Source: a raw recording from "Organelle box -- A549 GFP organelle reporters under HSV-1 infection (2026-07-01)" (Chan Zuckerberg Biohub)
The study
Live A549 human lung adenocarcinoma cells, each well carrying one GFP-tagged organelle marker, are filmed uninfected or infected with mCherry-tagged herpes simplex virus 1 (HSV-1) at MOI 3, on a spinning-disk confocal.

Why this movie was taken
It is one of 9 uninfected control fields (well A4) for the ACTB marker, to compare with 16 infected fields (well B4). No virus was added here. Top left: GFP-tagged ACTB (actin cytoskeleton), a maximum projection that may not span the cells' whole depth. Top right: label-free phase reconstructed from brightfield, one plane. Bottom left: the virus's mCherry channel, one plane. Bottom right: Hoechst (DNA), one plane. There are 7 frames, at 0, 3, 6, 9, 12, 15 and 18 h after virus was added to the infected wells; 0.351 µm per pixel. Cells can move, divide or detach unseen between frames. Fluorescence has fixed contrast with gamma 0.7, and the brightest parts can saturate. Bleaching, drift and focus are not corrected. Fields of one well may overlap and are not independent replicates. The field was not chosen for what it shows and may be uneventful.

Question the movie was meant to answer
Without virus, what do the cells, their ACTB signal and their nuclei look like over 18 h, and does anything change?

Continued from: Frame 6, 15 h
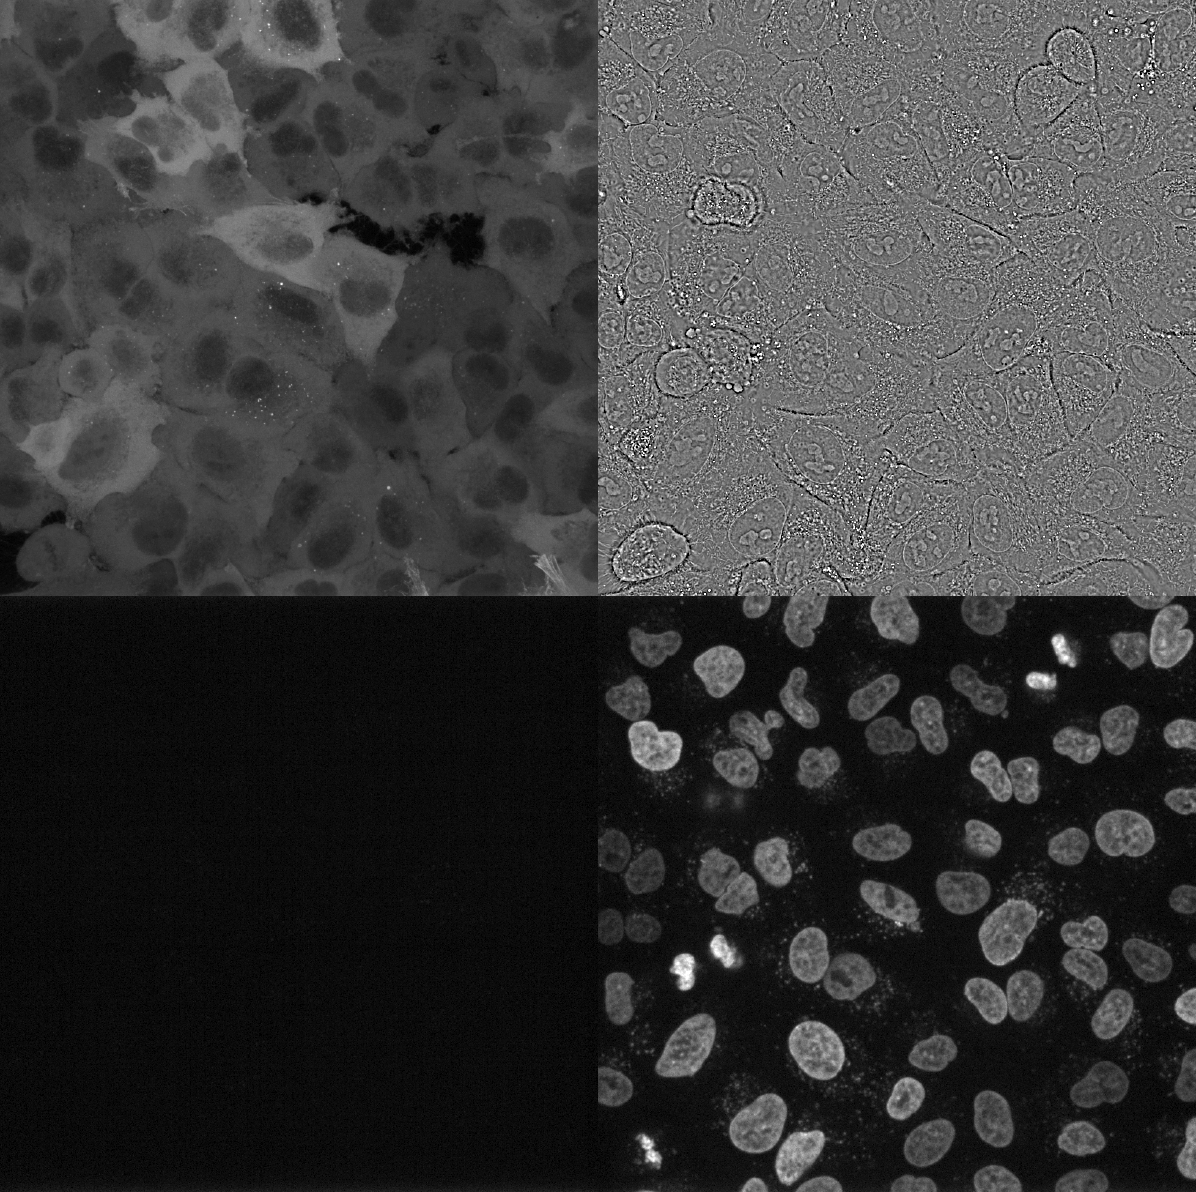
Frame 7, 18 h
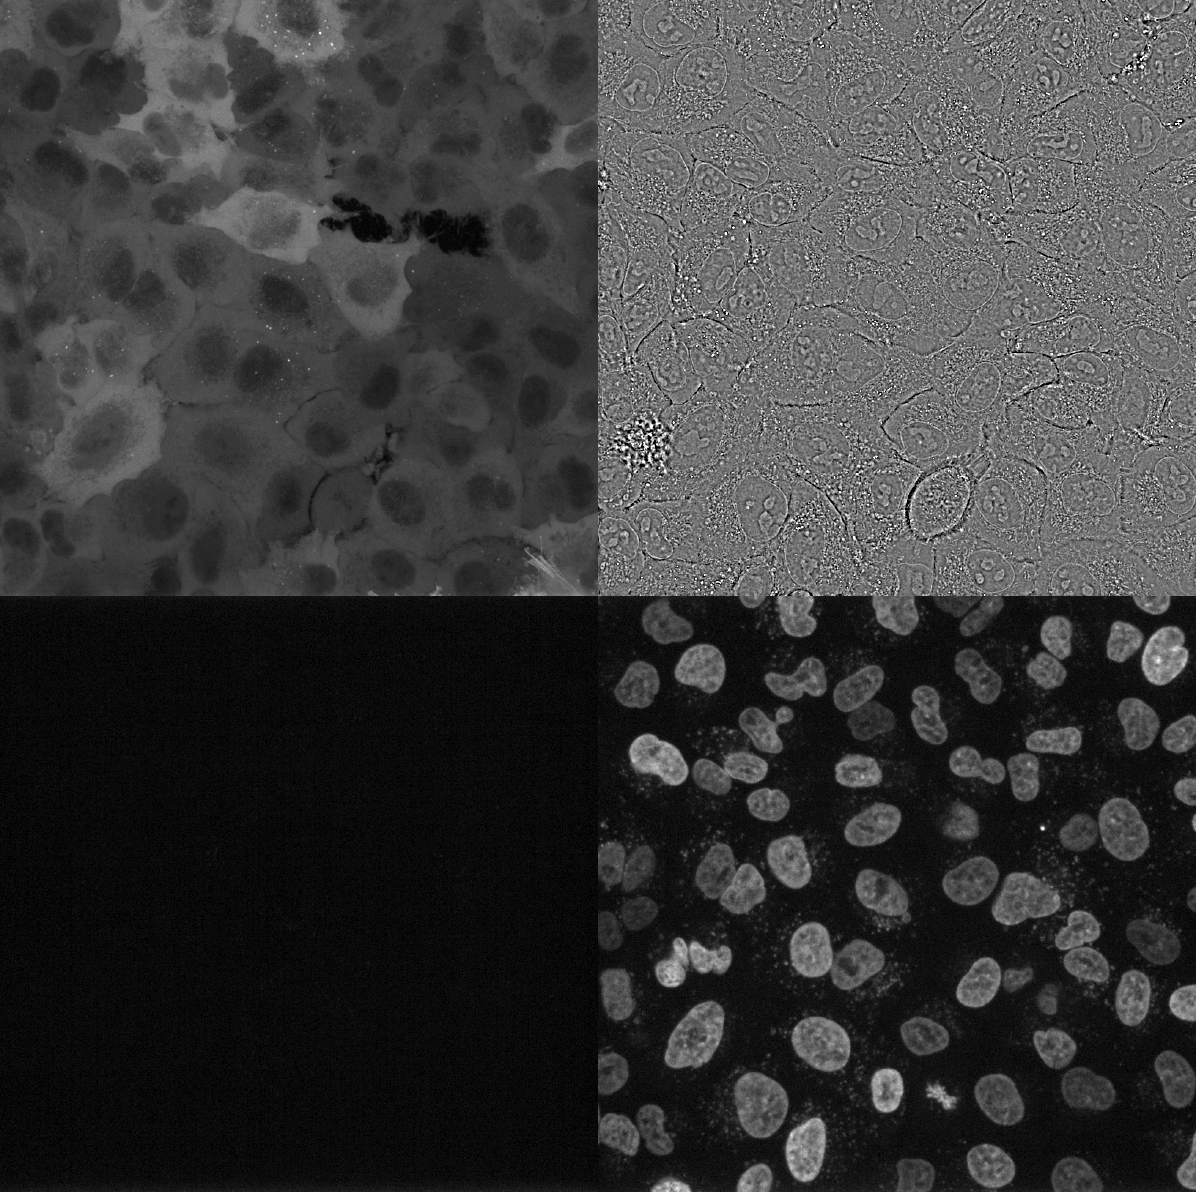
The burst of mitoses has largely resolved into respread daughters. All four cells dividing at 15 h now have paired interphase nuclei, including the one with dim DNA, which supports an out-of-focus division. The left anaphase pair still has bright, deeply lobed nuclei, again suggesting incomplete re-expansion soon after mitosis. At the lower left, the daughters have flattened and sealed the opening.

Division continues: a cell in the lower part of the sheet has rounded, with ragged condensed chromosomes suggesting prometaphase or metaphase and narrow gaps along its contacts. Nearby, one of two touching nuclei has probably become two small, dim ones, another unseen division. The budded nucleus persists, so that defect outlasted mitotic exit.

One cell was probably lost. The small, granular, bright-ACTB cell at the left, present since 0 h and still distinct at 15 h, no longer stands out in ACTB, and a coarse granular body lies in its place. Death is likely, though it could have lifted out of the imaged depth; it never had a clear in-plane Hoechst nucleus, so no nuclear breakdown can be shown.

Over 18 h, uninfected cells filled most of the space by migrating and dividing. ACTB stayed mainly diffuse and virus signal absent, so rounding, transient gaps and lobed nuclei alone cannot be taken as infection effects.

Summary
A549 epithelial cells close open substrate by migrating, spreading and dividing. In other cells, actin turnover drives protrusion, and a contractile cortex rounds mitotic cells before the daughters respread.

At 0 h the sheet surrounded a wide gap with a small island inside. ACTB-dark area fell from about 24% of the field to 9% at 6 h, 3% at 9 h and 1% at 18 h, part of it a cell with almost no GFP rather than open substrate. The cell with the heart-shaped nucleus ended about 85 µm from its 0 h position by 9 h. Divisions ran throughout: the upper border cell was rounded with condensed chromosomes at 6 h and gone by 9 h. One cell was in clear anaphase or telophase at 12 h and another probably so above the focal plane; four were in mitosis at 15 h, and one more at 18 h. Visible nuclei rose from about 43 to nearly 80, including edge fragments and any cells that moved in. The 12 h pair and the 15 h mitotic cells had respread within one 3 h interval. Several openings formed around rounded cells and later closed. ACTB stayed mainly diffuse, consistent with much of it being monomeric, although a projection of this kind can hide fine filaments.

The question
The movie answers this clearly for this field. Without virus, nearly all cells stay attached, move, divide and become crowded (0, 9 and 18 h). ACTB remains mostly cytoplasmic and lower over nuclei, with uneven expression between cells and no sheet-wide reorganisation. Most nuclei are oval with dark nucleoli. Their median area is about 250–260 µm² at 6–9 h and 190–200 µm² at 15–18 h, as small daughters accumulate and the sheet crowds, but lobed nuclei occur from 0 h and mitotic rounding is obvious at 6, 12, 15 and 18 h. Nuclear Hoechst dims over time, which bleaching or dye dilution could explain. The mCherry channel stays essentially empty.

Three-hour sampling hides most divisions. One bright-ACTB cell, distinct until 15 h, was probably lost by 18 h, leaving a granular body, so a single death is no infection signature. One field cannot set well-wide rates, and infection effects need the infected fields.

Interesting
1. Deeply lobed nuclei follow some divisions (island pair at 3 h; left pair at 18 h), and the island pair is smoother by 6 h. Lobing may mark slow nuclear re-expansion. Moderately sure. Test with a lamin or nuclear-envelope reporter imaged every few minutes. The budded nucleus at 15 and 18 h instead suggests a segregation error; its origin was unseen, so centromere labelling would help.

2. ACTB brightness appears inherited: the almost GFP-negative cell is replaced by two ACTB-dark cells at 12 h, leaving ragged ACTB-dark areas at 15–18 h where phase shows cells. This could reflect silencing or loss of the tag. Fairly sure of the pattern, not the cause. Test by sorting dark cells, genotyping the tag and tracking clones.

3. Bright cells at the lower right edge show coarse, bright ACTB strands, first as short streaks at 3 h, then as ragged patches at 6 h and long parallel strands at 9–18 h, rare elsewhere. They could be stress fibres, folds or retraction fibres. Weakly sure. Test with phalloidin and z-stacks, then myosin inhibition.

4. Two touching nuclei that looked binucleate from 0 h parted ways when only one divided by 12 h, so they were probably two cells. Moderately sure. A membrane marker would separate true binucleate cells from overlap before nuclei are scored in infected wells.

